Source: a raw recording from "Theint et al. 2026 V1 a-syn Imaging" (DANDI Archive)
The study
Lewy body dementias involve alpha-synuclein aggregates in cortical neurons. The authors inject primary visual cortex (V1) of Thy1-jRGECO1a mice with alpha-synuclein pre-formed fibrils, which seed aggregates, or a control solution, and image the awake mice through a cranial window over the following months.

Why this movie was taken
It is one of many recordings of spontaneous or visually evoked activity, not chosen for what it shows. The awake, head-fixed mouse faces a black screen, 4 months after injection; the file does not say which injection. Two-photon imaging, V1 upper layers, 200 µm deep. jRGECO1a brightens when neurons and their processes fire; aggregates are not reported. Left: fluorescence. Right: dF/F of the same field against each pixel's 30th percentile in the clip, 0% (black) to +78% (white), smoothed; faint flickering grain is photon noise. The clip is a 59.6 s excerpt: 150 frames, 0.4 s apart, each averaging 4 raw frames, so faster changes are blurred. Frames are rigidly aligned; motion in depth remains and bleaching is uncorrected. Pixels 1.1 µm; contrast fixed; orientation may be rotated or mirrored.

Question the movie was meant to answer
Which cells or processes change in brightness without a visual stimulus, when, how often, and how much together?

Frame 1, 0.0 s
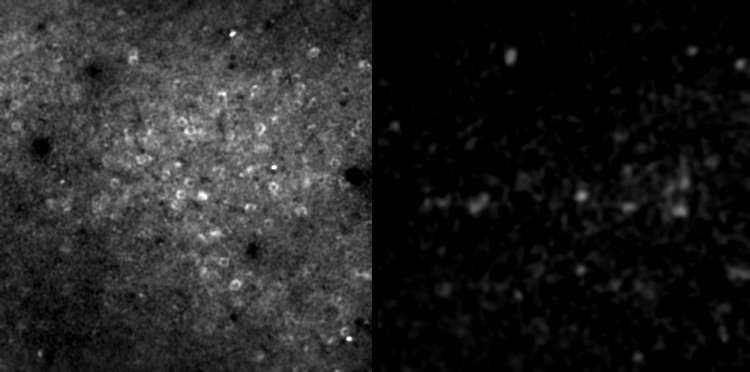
Pyramidal neurons of upper visual cortex, probably layer 2/3 at this depth, are caught in a sparse, low-activity state, with only a few raised above their own baseline. The cell bodies appear as small rings because jRGECO1a fills the cytoplasm and carries a signal that exports it from the nucleus. The haze between them is neuropil, the mesh of dendrites and axons too fine to resolve; Thy1-jRGECO1a lines also label layer 5 (PMC6181368), so deep-layer apical dendrites probably contribute. The round dark gaps are probably blood vessels. A few compact, very bright spots may be indicator stored in lysosomes, as seen in jRGECO1a neurons elsewhere (PMC4846379); resting brightness alone does not show firing.

When a neuron spikes, calcium enters through voltage-gated channels, binds the sensor and brightens it; pumps and buffers then clear it quickly, with half-decay times of 110–180 ms in V1 of these lines (PMC6181368), so one 0.4 s step can follow a burst nearly to baseline. With a black screen, firing must come largely from recurrent cortical input and the animal's arousal or movement. The recording asks how often cells fire this way and how much together; in this study, seeded alpha-synuclein could alter that, but the injection here is unknown.

In dF/F, several scattered soma-sized spots are moderately raised, and one elongated signal beside a spot may be a dendrite. Most cells and the neuropil stay near baseline, so no population-wide event is under way. Calcium may already be decaying from earlier spikes.

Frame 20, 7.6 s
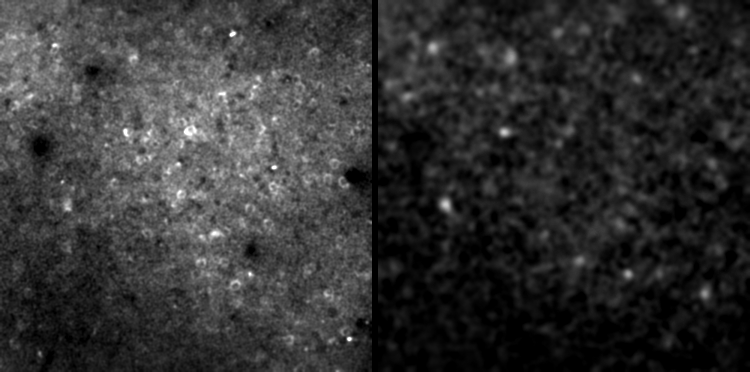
Individual pyramidal neurons fire brief, scattered bursts, and the active set turns over within seconds. Two widely separated cells, one at lower left and one near the lower-right corner, are already at the top of the dF/F scale at 2.8 s. One of the central cells and a lower-right neuron follow at 4.8 s. At 5.2 s two somata in the central cluster, one beside the large vessel and another below it brighten together. Within 1.2 s most are near baseline, as expected if firing stopped and pumps cleared the calcium. A different cell at lower right reaches the top of the scale at 7.2 s. One of the central pair is bright again now, probably from renewed spiking, while a cell nearer the opposite vessel has joined it. Shared recurrent input could align these few cells, but one coincidence does not show a stable ensemble.

The neuropil also swings as a whole: it rises clearly across the field from 3.6 to 4.4 s, is near baseline at 6.4 s and is raised again now, mostly in the upper half. A patch over a vessel stays dark, which fits summed dendritic and axonal calcium, perhaps an arousal-linked wave of input. Movement in depth is an unlikely cause, because compact spots and capillaries keep their contrast while the neuropil rises and falls. Neuropil and somata are not locked together, since the strongest bursts came while the neuropil was only weakly or modestly raised.

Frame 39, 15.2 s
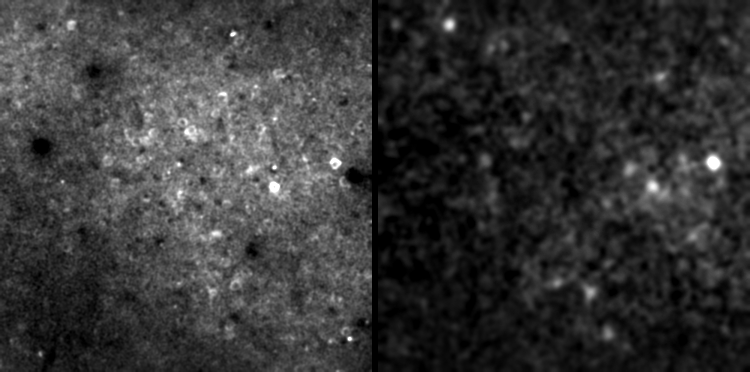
The network drops into near-silence and then recovers into strong somatic firing. By 10.0 s neuropil signal has fallen across the whole field to about 11% below its mean brightness and only two spots stand out, one of them a soma below centre fading from a burst at 9.6 s. Rings, capillaries and compact spots hold their place and contrast, so falling shared input explains the dip better than tissue movement. Neuropil recovers weakly at 11.2 s and dips again at 12.0 s. At 12.8 s a few widely separated somata brighten while the neuropil stays low. As neuropil rises across the field at 13.2–13.6 s, the lower-right neuron that fired at 4.8 s fires again; all have largely faded by 14.0 s.

Now a pyramidal neuron beside a vessel reaches the top of the dF/F scale, having been near baseline 0.4 s earlier, so it probably fired a burst of spikes. This is the same cell that burst at 5.2 s. The bright-ringed soma right of centre, already brightening at 14.8 s, fills in as it joins, and a distant cell brightens with them. The neuropil around the neighbouring pair is also raised, probably from shared local input or the active cells' own dendrites, with some out-of-focus light possible. Most other somata remain quiet, so this is a small group, not a population-wide event.

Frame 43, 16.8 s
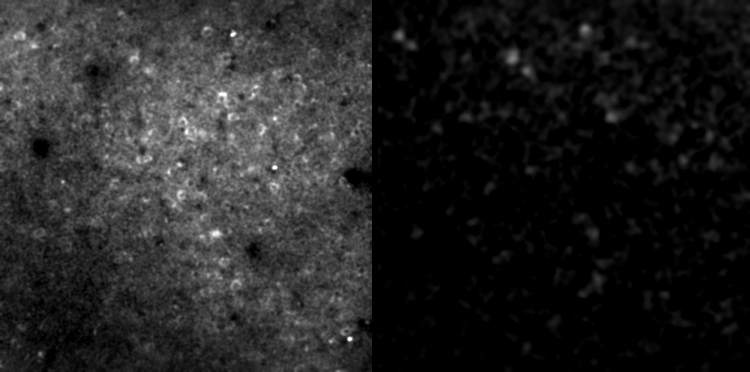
The strongly active pyramidal neuron beside the vessel stops firing, or fires much less, and the group around it disbands. Its dF/F stays at the top of the scale through 15.6 s, drops by 16.0 s and is weak at 16.4 s, with its ring dimming in place, a course that fits a burst continuing to about 15.6 s followed by pumps and buffers clearing calcium. The bright-ringed soma right of centre falls from filled to a plain ring between 15.2 and 15.6 s. One 0.4 s step is enough for that, because jRGECO1a signal in these mice halves in under 0.2 s once firing stops (PMC6181368).

Neuropil behaves differently: it spreads across nearly the whole field and peaks at 15.6 s, while the bright-ringed soma has already faded, then falls to or below baseline almost everywhere by 16.8 s. Somatic bursts and summed dendritic and axonal input therefore end at different times. Waning shared input is the likeliest reason for the neuropil's fall, since the surrounding rings, vessels and compact spots stay in focus. A few upper-field somata stay modestly raised, and one appears only now. Cells like this are nearly invisible at rest because unbound jRGECO1a is dim, so a ring that appears is itself evidence of firing.

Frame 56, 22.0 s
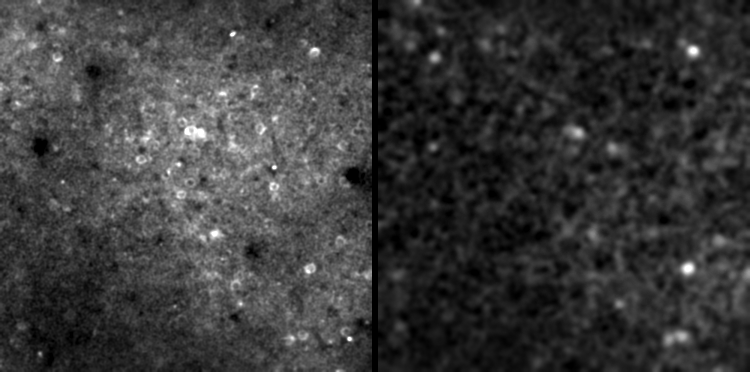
The network fires one strong burst, falls into a deep lull, and then returns in short episodes carried by largely different pyramidal neurons. At 17.2 s an upper-right soma fills to the top of the dF/F scale as neuropil rises in the upper half of the field; 0.4 s later the whole field is nearly silent and only that cell keeps a visible residue. The lull at 17.6 s is nearly as deep as the one at 10.0 s. At 18.4 s a neighbouring pair, a central soma and a cell near the far corner reach high dF/F together as neuropil partly recovers. All have faded by 19.2 s, consistent with brief firing and fast calcium clearance.

Activity then passes to other cells. Several fire around 20.0 s over low neuropil, including one near the upper edge and another low in the field at 20.4 s. A lower-right corner cell brightens at 21.2 s, reaches the top of the scale at 21.6 s and is weaker now. Two widely separated somata are now the strongest. One of them, at lower right, fired before at 4.8 and 13.6 s. The central pair is moderately raised and neuropil is raised across the field. Shared input or arousal may therefore lift many processes while bringing only a few cells to fire strongly. The central pair's rings were there throughout, so its rise is calcium entering cells already in view.

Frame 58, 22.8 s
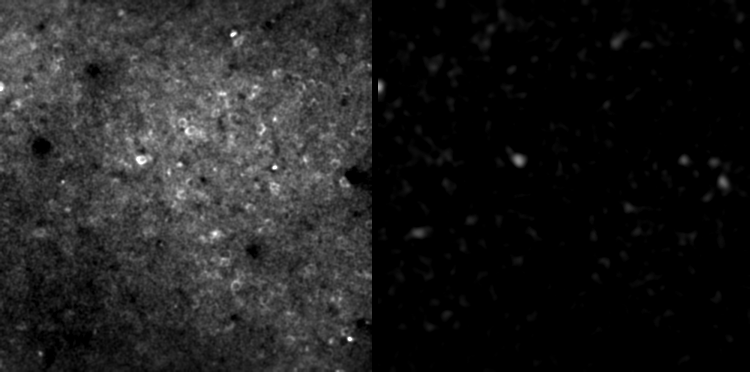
The network falls from a moderately active state into another field-wide trough within 0.8 s, and the cells that stand out change at each step. By 22.4 s the two strongest pyramidal neurons have lost most of their dF/F and the central pair has dropped to near baseline, while a soma near the upper vessel brightens further, then fades by 22.8 s. Neuropil weakens first, then falls to or below baseline almost everywhere.

Firing and shared input both probably wane. The two strong cells dim in place, about 70% above baseline at 22.0 s, 25–30% at 22.4 s and none at 22.8 s, which fits a brief burst and calcium clearance. The lower-right cell becomes too dim to see, as it was before it fired, because its resting jRGECO1a barely exceeds the neuropil. Other rings, capillaries and compact spots keep their contrast through the drop.

One soma left of the central pair runs against the trend: its ring was already visible at 22.0 s, and it brightens at 22.8 s while its surroundings dim, so it is probably firing as the shared input falls away. Weaker spots beside the opposite vessel may be small responses.

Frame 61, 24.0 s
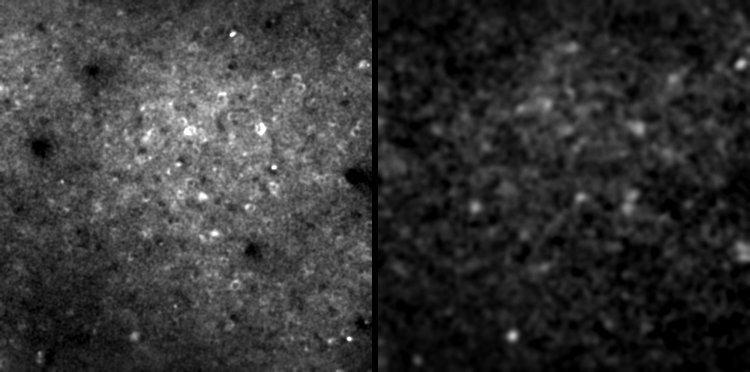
The network climbs out of its trough, with a few pyramidal neurons rising before the neuropil recovers. Neuropil is at or below baseline almost everywhere at 23.2 s, yet a soma in the central cluster already brightens there. A second soma to its right follows at 23.6 s. Both were visible as rings beforehand and thicken in place, so they are spiking. Both are still raised at 24.0 s, the second most strongly.

Neuropil returns weakly at 23.6 s, then spreads across the field by 24.0 s, most strongly in the upper half. Recurrent or arousal-linked input probably recruits many processes within 0.4 s. The cells that led it show that individual neurons can fire before the shared signal becomes visible, although two cells do not show that they trigger it. Several compact spots below the central cluster and a soma near the lower edge also rise. They were barely visible earlier, as expected for cells with dim resting indicator.

The soma that fired at 22.8 s falls near baseline by 23.2 s while its ring remains visible, which fits calcium clearance within one step.

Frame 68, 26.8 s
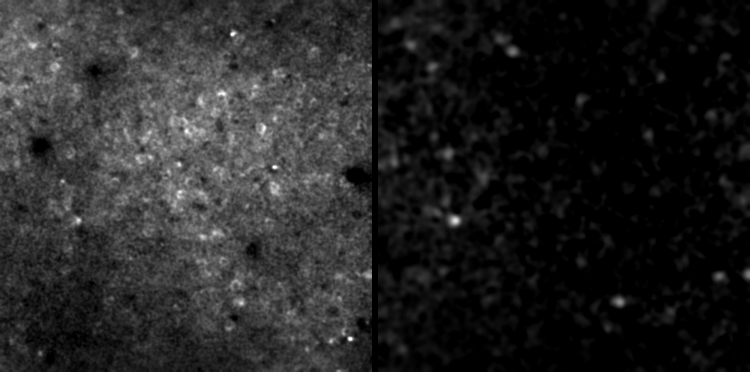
The network swings through dim and partly recovered states, and individual pyramidal neurons take turns firing. Neuropil falls by 24.4 s and partly returns at 24.8–25.2 s with eight to ten scattered somata active, including a cluster in the upper right and one at far left; most of these have faded by 25.6 s. So many at once suggests a common input that reaches scattered cells and passes quickly.

The clearest burst is then a neuron against the right-hand vessel, at the top of the dF/F scale at 25.6 s. It declines over the next 0.8 s in place, so spiking followed by calcium clearance explains it. A few other right-side somata are raised with it, perhaps through shared input.

Weak neuropil signal shifts from the lower right at 25.6 s to the upper left by 26.4 s, and a left-edge soma fires strongly at 26.0–26.4 s. Rings and capillaries stay equally sharp on both sides, so input probably differs between regions about 300 µm apart. Now the right half is near baseline, and one compact left-side spot, not seen earlier in the interval, stands out; it may be a small process or a cell only partly in the focal plane.

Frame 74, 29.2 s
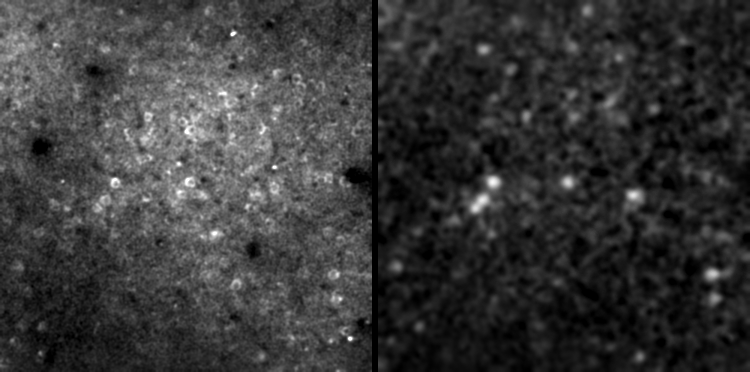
The network stays near baseline for about 2 s, with only a few pyramidal neurons active at a time, then a small group and the neuropil rise together at 29.2 s. The left-side spot from 26.8 s persists through 27.2 s and is gone by 27.6 s. A central soma is moderately raised from 27.2 to 28.0 s, then others take over at 28.4 s, all over nearly silent neuropil.

Neuropil begins to recover at 28.8 s and covers the field by 29.2 s. That central soma and another to its left, raised at 28.4 s, now brighten strongly together. Both were already visible as rings, so renewed spiking, perhaps under shared recurrent or arousal-linked input, is likely. The adjoining pair below the left soma and two cells at lower right come into view only now. Cells with dim resting indicator would do this when they fire, so they probably belong to the same small group.

Before this, weak neuropil signal had moved from the left to the lower right, reversing the earlier shift. With rings and vessels steady on both sides, such back-and-forth more likely reflects input that differs between neighbouring patches of cortex than tissue tilting, though the signal is faint.

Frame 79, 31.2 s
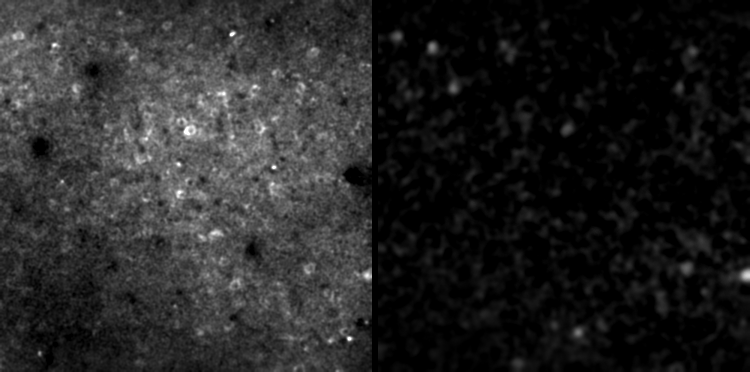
The small group breaks up within 0.4–0.8 s, and the network sinks back to sparse, rotating activity. At 29.6 s the neuropil falls near baseline across the field and most of the group fades, but one of the pair below the left soma stays strongly raised and is weak only at 30.0 s. The left soma remains a faint ring as it dims, which fits calcium clearance. The central soma also falls within one step, keeping a faint ring, so its 29.2 s brightening was probably a brief burst.

A compact, filled-looking cell at upper right reaches the top of the scale at 30.0 s, alone over quiet neuropil, and is weak by 30.4 s. It was barely visible before and after. Neighbouring rings hold steady, so a brief burst is likely, perhaps in a cell whose body lies partly above or below the focal plane.

Neuropil rises clearly at 30.8 s without strong somatic recruitment, then drops again by 31.2 s. This is a clean case of shared dendritic and axonal signal rising while few cells fire. Different upper-left rings and a bright cell at the right edge now stand out, another handover of activity.

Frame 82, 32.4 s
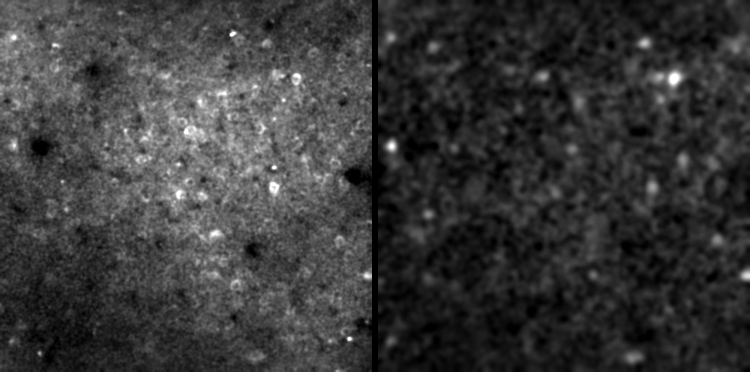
The network leaves its trough in one step between 31.6 and 32.0 s, when neuropil rises across the field and about eleven scattered pyramidal neurons are active together, the largest group so far. Before that, only a few cells stood out over near-silent neuropil, including a compact upper-left spot that peaked at 31.6 s. The joint rise probably reflects shared recurrent or arousal-linked input: several rings brighten where they already were, including the bright-ringed soma right of centre, while capillaries and compact spots do not change.

Participation is brief. By 32.4 s the central pair and the pair below it have lost most of their dF/F, although neuropil stays raised and several of their rings remain visible, which fits clearance after brief firing. The bright-ringed soma declines more slowly.

Meanwhile an upper-right neuron, only moderately raised at 32.0 s, reaches the top of the scale. Its ring was already visible, and it is the same cell that burst at 17.2 s, so it is a repeat firer. A right-edge cell stays bright throughout, despite the changing neuropil; sustained firing is likely, though it lies at the image border.

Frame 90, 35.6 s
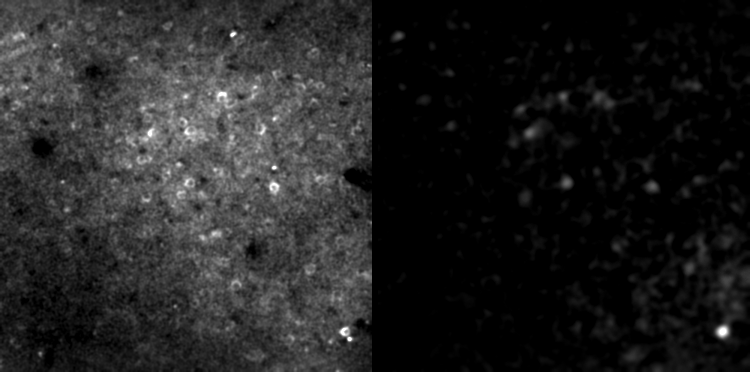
The network slides from shared activity into a trough of moderate depth, while strong firing passes briefly from cell to cell. The upper-right neuron stays near the top of the scale through 32.8 s and weakens by 33.6 s with its ring still visible, fitting calcium clearance after a burst. Three neighbouring somata at lower left and the neuron beside the right-hand vessel that burst at 5.2 and 15.2 s also brighten at 32.8 s, along a band of raised neuropil. Shared local input could recruit the lower-left group, whose members are dim at rest.

Single cells then take over: an upper-left soma at 33.2 s, one beside the left vessel at 34.0 s and another near the top at 34.4–34.8 s, each fading within one or two steps.

By 35.2 s neuropil has dropped in the lower half, and by 35.6 s almost everywhere except the lower right. Brief streaks in the upper-left tissue suggest slight sideways motion there, but rings, vessels and compact spots stay in view, so lost input is the likelier cause. The lower-right soma now at the top of the scale shows a faint ring at 34.8 and 35.2 s before it brightens, and the compact spot beside it does not change, which makes spiking the best explanation.

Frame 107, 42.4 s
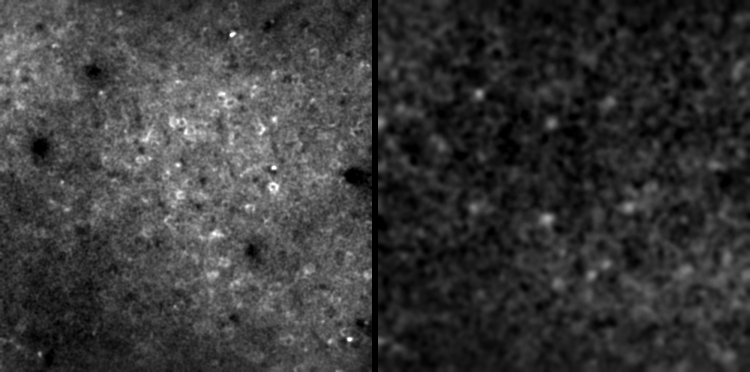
The network shows its clearest split yet between shared neuropil signal and strong somatic firing. Neuropil is raised across the field at 36.8 s and again now, yet only scattered pyramidal neurons are modestly raised. Between these rises comes the deepest trough so far, at 38.4 s, when the field dims to about 13% below its mean and no soma stands out. The strongest cells also fire between the rises: a soma in the lower central group at 38.0 s over near-silent neuropil, then a compact cell to its upper right, near the top of the scale at 39.2 s over weak neuropil. Strongest of all, the neuron against the right-hand vessel that burst at 25.6 s fires again at 40.4–40.8 s and clears by 41.6 s. Broad, perhaps arousal-linked input may lift many processes without driving many cells to strong firing.

The compact cell dims in place over about a second, longer than clearance alone needs, so some firing probably continued. From 40.0 to 40.8 s the familiar bright-ringed soma right of centre is also raised, its ring present throughout.

The lower-right soma from 35.6 s decays to a faint ring by 36.8 s beside its unchanged bright spot, as expected after a burst ends.

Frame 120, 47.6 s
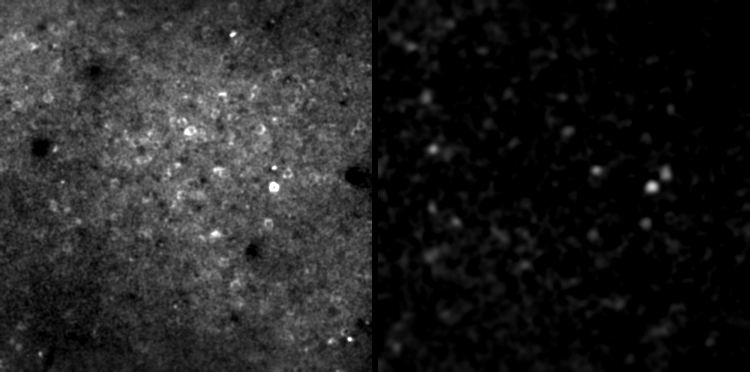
The network holds a sustained shared neuropil signal, dips, and then produces the movie's strongest joint burst before another field-wide trough. Neuropil stays clearly raised from 43.2 to 45.2 s while different cells take turns. It falls by 45.6 s, when a central soma that fired at 29.2 s bursts alone. It partly recovers, and at 46.8 s about eleven somata are active, three of them widely separated and at the top of the dF/F scale. By 47.2 s neuropil peaks and the strongest firing has moved to three adjacent cells: the bright-ringed soma right of centre, the soma below it and a neighbour to its upper right.

The bright-ringed soma gives strong evidence for spiking. Its ring is visible from the start, it brightens until it looks filled at 46.8–47.2 s, and the compact spot just above it barely changes. It stays strongly raised at 47.6 s as neuropil drops, so it probably kept firing, because jRGECO1a would otherwise clear within about 0.4 s (PMC6181368). The soma below it and the upper-right neighbour fade by then.

The upper-left corner cell, which also burst at 44.8 s, and the left-edge cell decay by 47.6 s. Repeated firing by the corner cell is likely, since both bursts arise at the same ring.

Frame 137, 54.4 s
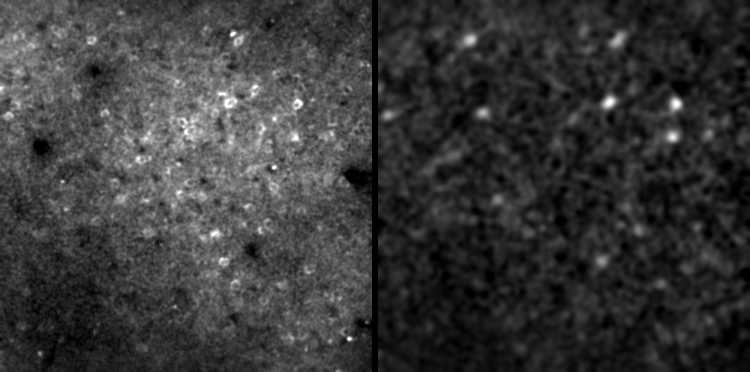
The network passes through brief group firing and a deep trough, then recovers with a group of upper-field somata active together. The bright-ringed soma right of centre stays raised at 48.0 s and returns near baseline by 48.8 s with its ring still visible, as spiking followed by calcium clearance should look. The right-hand vessel neuron fires again at 48.0 s.

A right-side soma rises at 49.2 s and is at the top of the scale at 49.6 s, when several scattered cells and the neuropil are raised with it. At 50.0 s it and a left central soma remain at the top while the neuropil has dropped, and both are quiet by 50.8 s. Brief bursts are likely, the first lasting about a second. Neuropil then falls almost everywhere at 52.0 s, to about 11% below the mean brightness. A lower-edge cell stands out strongly at 53.2 s and is gone by 54.4 s.

Now neuropil is raised across the field with several strong upper-field somata, seven cells in all. Shared recurrent or arousal-linked input could do this. Some of their rings become distinct only now, but compact spots and vessels beside them are unchanged, so calcium entry rather than refocusing probably reveals them.

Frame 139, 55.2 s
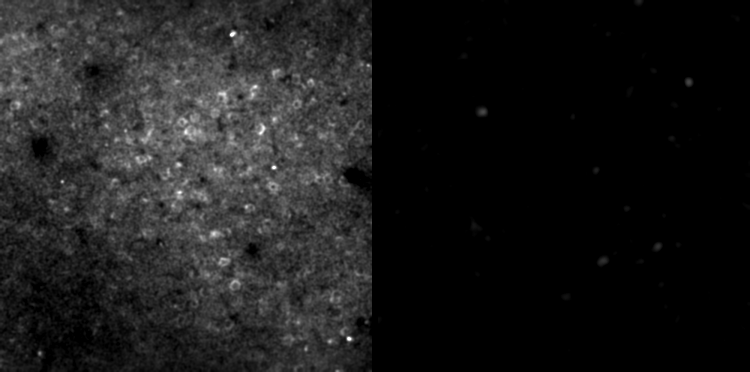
The network hands activity from the upper-field group to a different small set of pyramidal neurons, then drops within 0.4 s into a trough as deep as the one at 38.4 s. By 54.8 s most of that group has faded, while a left-side soma, one right of centre and one just below the lower vessel reach the top of the scale over weakened neuropil. All three had begun to brighten at 54.4 s as rings, so the two sets overlap: brief spiking, perhaps under a shared input that reaches different cells at slightly different times.

By 55.2 s neuropil is at or below baseline across the field and no soma stands out. The three keep recognisable rings but only weak residual dF/F, so firing stopped and calcium is clearing. jRGECO1a in these mice halves in under 0.2 s (PMC6181368), so one step is enough to empty active somata and processes alike, provided their input stops together. An upper soma that fired at 54.4 s fades beside a compact spot that stays bright, as calcium clearance predicts. Capillaries also keep their contrast, so a real, nearly synchronous pause in input is a better reading than movement in depth, although the cause of the pause is not visible.

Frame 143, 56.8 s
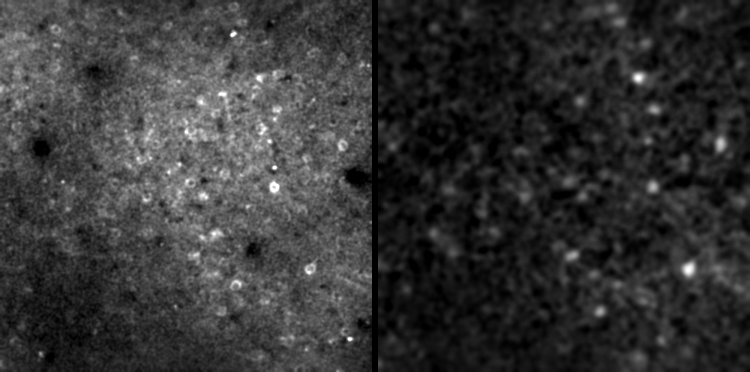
The network comes out of its trough slowly and then quickly. Almost no pyramidal neuron is strongly active for over a second, from 55.2 to 56.4 s, the longest quiet stretch since 12 s. By 56.8 s the neuropil is raised across the field with several right-side somata. The previous trio's residual dF/F is largely gone by 55.6 s, fitting calcium clearance. A central soma stands out, filled but only moderately raised, at 56.0 s and is lost by 56.4 s. That is within the speed of jRGECO1a clearance, so a brief burst is likely.

Neuropil returns weakly at 56.4 s, then rises broadly with the soma group, as shared recurrent or arousal-linked input could produce. The bright-ringed soma right of centre is a strong case for spiking, because its ring persists throughout and fills now, as it did at 15.2 and 46.8 s. A lower-right cell reaches the top of the scale. It is the neuron that fired at 4.8, 13.6 and 22.0 s, so its faintness just before fits a cell with dim resting indicator that fires again. The soma above the right-hand vessel also becomes a clear ring only as it brightens.

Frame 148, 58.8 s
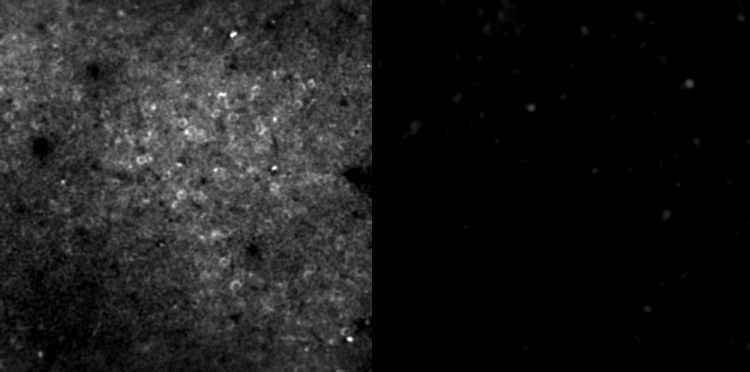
The network shows one sustained active cell against fluctuating neuropil, then falls into another near-complete trough. The lower-right pyramidal neuron stays near the top of the dF/F scale from 56.8 to 58.0 s with its ring visible, while neuropil sinks below baseline through the centre at 57.6 s and recovers across the field at 58.0 s. Repeated spiking partly independent of the summed neuropil signal is therefore likely, since calcium from one burst would have cleared. By 58.4 s it has lost about three quarters of its dF/F while a faint ring remains, the fall expected when firing stops.

The bright-ringed soma right of centre is back to a plain ring by 57.2 s. That single-step fall fits a short burst at 56.8 s and the indicator's fast decay.

At 58.4 s about eight other somata rise moderately together over raised neuropil. By 58.8 s almost all dF/F vanishes in active and quiet tissue alike, the third trough of this depth after those at 38.4 and 55.2 s. Capillaries, rings and compact spots look the same as before it. Shared input has therefore probably stopped across the field at once, with calcium clearing behind it.

